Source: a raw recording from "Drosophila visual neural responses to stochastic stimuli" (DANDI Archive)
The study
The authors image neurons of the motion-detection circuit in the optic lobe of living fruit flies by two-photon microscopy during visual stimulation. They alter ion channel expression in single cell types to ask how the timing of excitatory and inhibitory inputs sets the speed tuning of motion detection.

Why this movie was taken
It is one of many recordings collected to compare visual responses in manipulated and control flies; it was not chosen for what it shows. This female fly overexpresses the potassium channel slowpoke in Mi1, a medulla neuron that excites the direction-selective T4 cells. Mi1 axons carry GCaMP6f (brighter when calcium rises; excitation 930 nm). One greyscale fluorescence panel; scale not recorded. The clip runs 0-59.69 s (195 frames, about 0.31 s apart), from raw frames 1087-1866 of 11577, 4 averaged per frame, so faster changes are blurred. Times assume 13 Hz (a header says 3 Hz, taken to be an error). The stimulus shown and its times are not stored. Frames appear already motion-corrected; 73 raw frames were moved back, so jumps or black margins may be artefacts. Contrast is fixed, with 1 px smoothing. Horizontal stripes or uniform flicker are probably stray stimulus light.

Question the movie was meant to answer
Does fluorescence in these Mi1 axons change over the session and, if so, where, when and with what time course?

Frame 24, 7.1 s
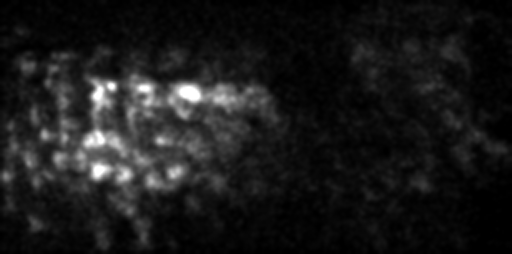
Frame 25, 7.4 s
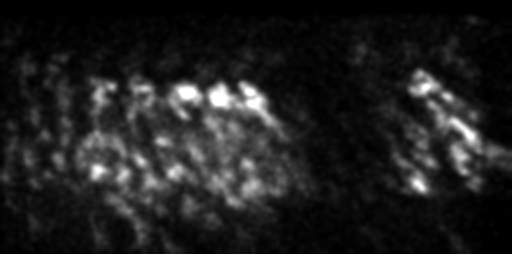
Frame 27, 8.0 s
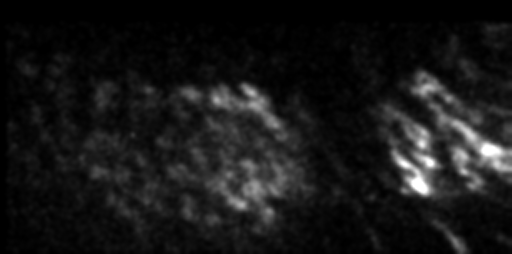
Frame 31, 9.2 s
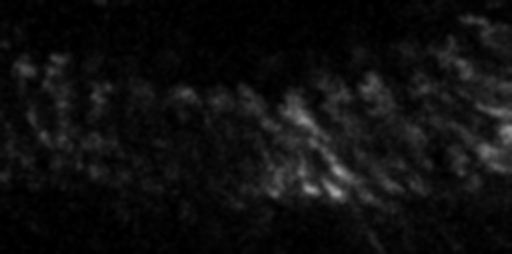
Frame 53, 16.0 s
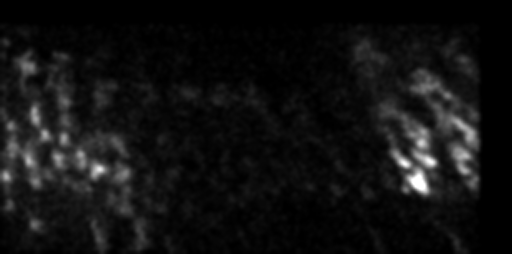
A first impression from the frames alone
Processes run beyond the supposed deepest Mi1 arbors, so the layer order may be reversed or another cell type labelled. Seen: thin processes leave the array beyond the deep swellings under upright columns (7.1-7.4 s) and under the gap (8.3, 16.9, 17.5, 27.1, 29.2 s). At 17.5 s one looks nearly continuous with a slanted shaft. Known: Mi1 ends in M9/M10 and its cell body lies in the cortex beyond M1, so no Mi1 process should leave past M10. Inference: these may be cell-body fibres, making the 'deep' swellings M1 and the 'outer' arbors M9/10. Off-target labelling is the alternative. Every outer-first or deep-first statement in the notes depends on this.

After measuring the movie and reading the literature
Thin processes are probably ordinary Mi1 axon stems
Fine processes really do leave one side of the bright arbor band, and similar ones in four other recordings suggest that most are the normal stems joining the layers of one cell type, but nothing in these movies fixes which layers are in view.

The first reader saw thin neurites beyond the swellings they took as the deepest Mi1 arbors, and proposed cell-body fibres (making the swellings M1) or off-target labelling.

What cannot be tested comes first: there is no layer marker, orientation, z-stack or soma in view, so cell type and layer are inferred throughout.

The neurites are real. Nine ridges sit at fixed positions; 9 of 9 repeat in odd and even frames and 8 of 9 in quiet frames without registration margins. Averaging did not create them. It may have created the continuous line at 17.5 s: in 3 of 3 events that shaft peaks 3-7 frames before the slanted column, and in frames 79-80 it is lit while the column is dark. The pair should not be read as one cell.

Similar processes appear in 4 of 5 other movies; the fifth is too dim. In control 2854 they occur in every depth window between a thick band and a second, dimmer arbor layer. Mi1 carries arbors in M1, M5 and M9/10 on one axon (established knowledge). Stems between layers are therefore expected, and the simplest reading is that the swellings are not the last Mi1 layer (about 70%).

Activity gives limited support. With the shared signal removed, 36 of 41 shafts in five movies match nearby lower-tier tissue above a time-shift null, 7 of 9 here. But the nearby match is clearly the best one in only 20 of 41 (4 of 9 here), so neighbours firing together could produce much of it. Two shafts under the gap, x373 and x409, fail outright.

Which layers these are remains open. The axon label and the known large M8-10 arbor (PMC6079023) favour M8-10 with stems running to M5, which would invert the assumed order. Fibres beyond the opposite face in 2706 and 2951 look like cell-body fibres outside M1 and favour M1-M5, which would not. Tier spacing does not decide it: scale is unrecorded and this movie shows four depth peaks, not two. I had leaned harder on M8-10 at first and have lowered it to about 45%.

So the reader was right to distrust the layer order, but the proposed cell-body fibres are not needed. Activity statements should say upper and lower tier, without layer names. A second labelled cell type stays possible for x373 and x409, as do Mi1 cells lying out of plane. A z-stack with a layer marker and a driver stain would decide.

The source paper could not be opened. This is a useful caution about orientation and ordinary biology otherwise.

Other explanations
(a) Cell-body fibres, the band being M1 (first reader's main idea), about 10%. For: oblique fibres beyond a band exist in 2706 (5 ridges) and, by eye, 2951. Against: those lie on the opposite face from the processes at issue; in 2854 the processes head for another arbor layer. Test needed: tracing to somata; cannot be run.
(b) A second, off-target cell type as the main source, about 15%; as the source of x373 and x409 only, perhaps 25%. For: both fail the local match; x373 leads the in-line column in 3 of 3 events and its small boutons light while the arbors are dark. Against: an Mi1 with its arbor out of plane predicts the same. Test needed: driver stain; cannot be run.
(c) Registration, averaging or stray-light artefact for the ridges, about 2%: odd, even and clean quiet frames agree.

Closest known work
PMC6079023 (opened, matching passages) is nearest: two-photon imaging of Mi1, with M8-10 given as its largest grouped arbor area. Same: cell type and perhaps stratum. Differs: ex vivo, Y-GECO, L1 optogenetics; stems not discussed in the passages read.
PMC5435463 (opened, matching passages): EM connectome placing T4 dendrites in M10, the most proximal stratum, with Mi1 as input. Differs: no calcium imaging.
PMC7069908 (opened, matching passages): review of T4 inputs including Mi1; no layer orientation in those passages.
PMC12346307 (opened, matching passages): nothing on Mi1 layers found.
Left as new: nothing biological; only the lag between shaft x373 and its apparent column in this fly, unexplained.

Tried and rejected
Same cell for shaft x373 and slanted column: tested at lags -3 to +8; not supported. Plain correlation to identify cells: best matches in 2854 lay -24 to +128 px away, so it was repeated with the shared signal removed and a time-shift null; even then several best matches are distant, e.g. x141 (0.75 elsewhere against 0.68 nearby), x35 (0.65/0.62), x241 (0.39/0.25), x409 (0.32/-0.06). Far-face fibres: none in 2762, 5 ridges in 2706, 1 in a 68-px strip of 2854 that is too narrow to judge; the main movie's top strip has weak blobs (0.9-2.9) and one stronger spot at x20. Firm M8-10 assignment, held in my first version, was withdrawn: tier spacing and far-side fibres do not settle it. 2338 was too dim. Projection: ridges could include neighbours above or below the plane, and 4-frame averaging plus 1 px smoothing can merge successive signals, as in frame 58.

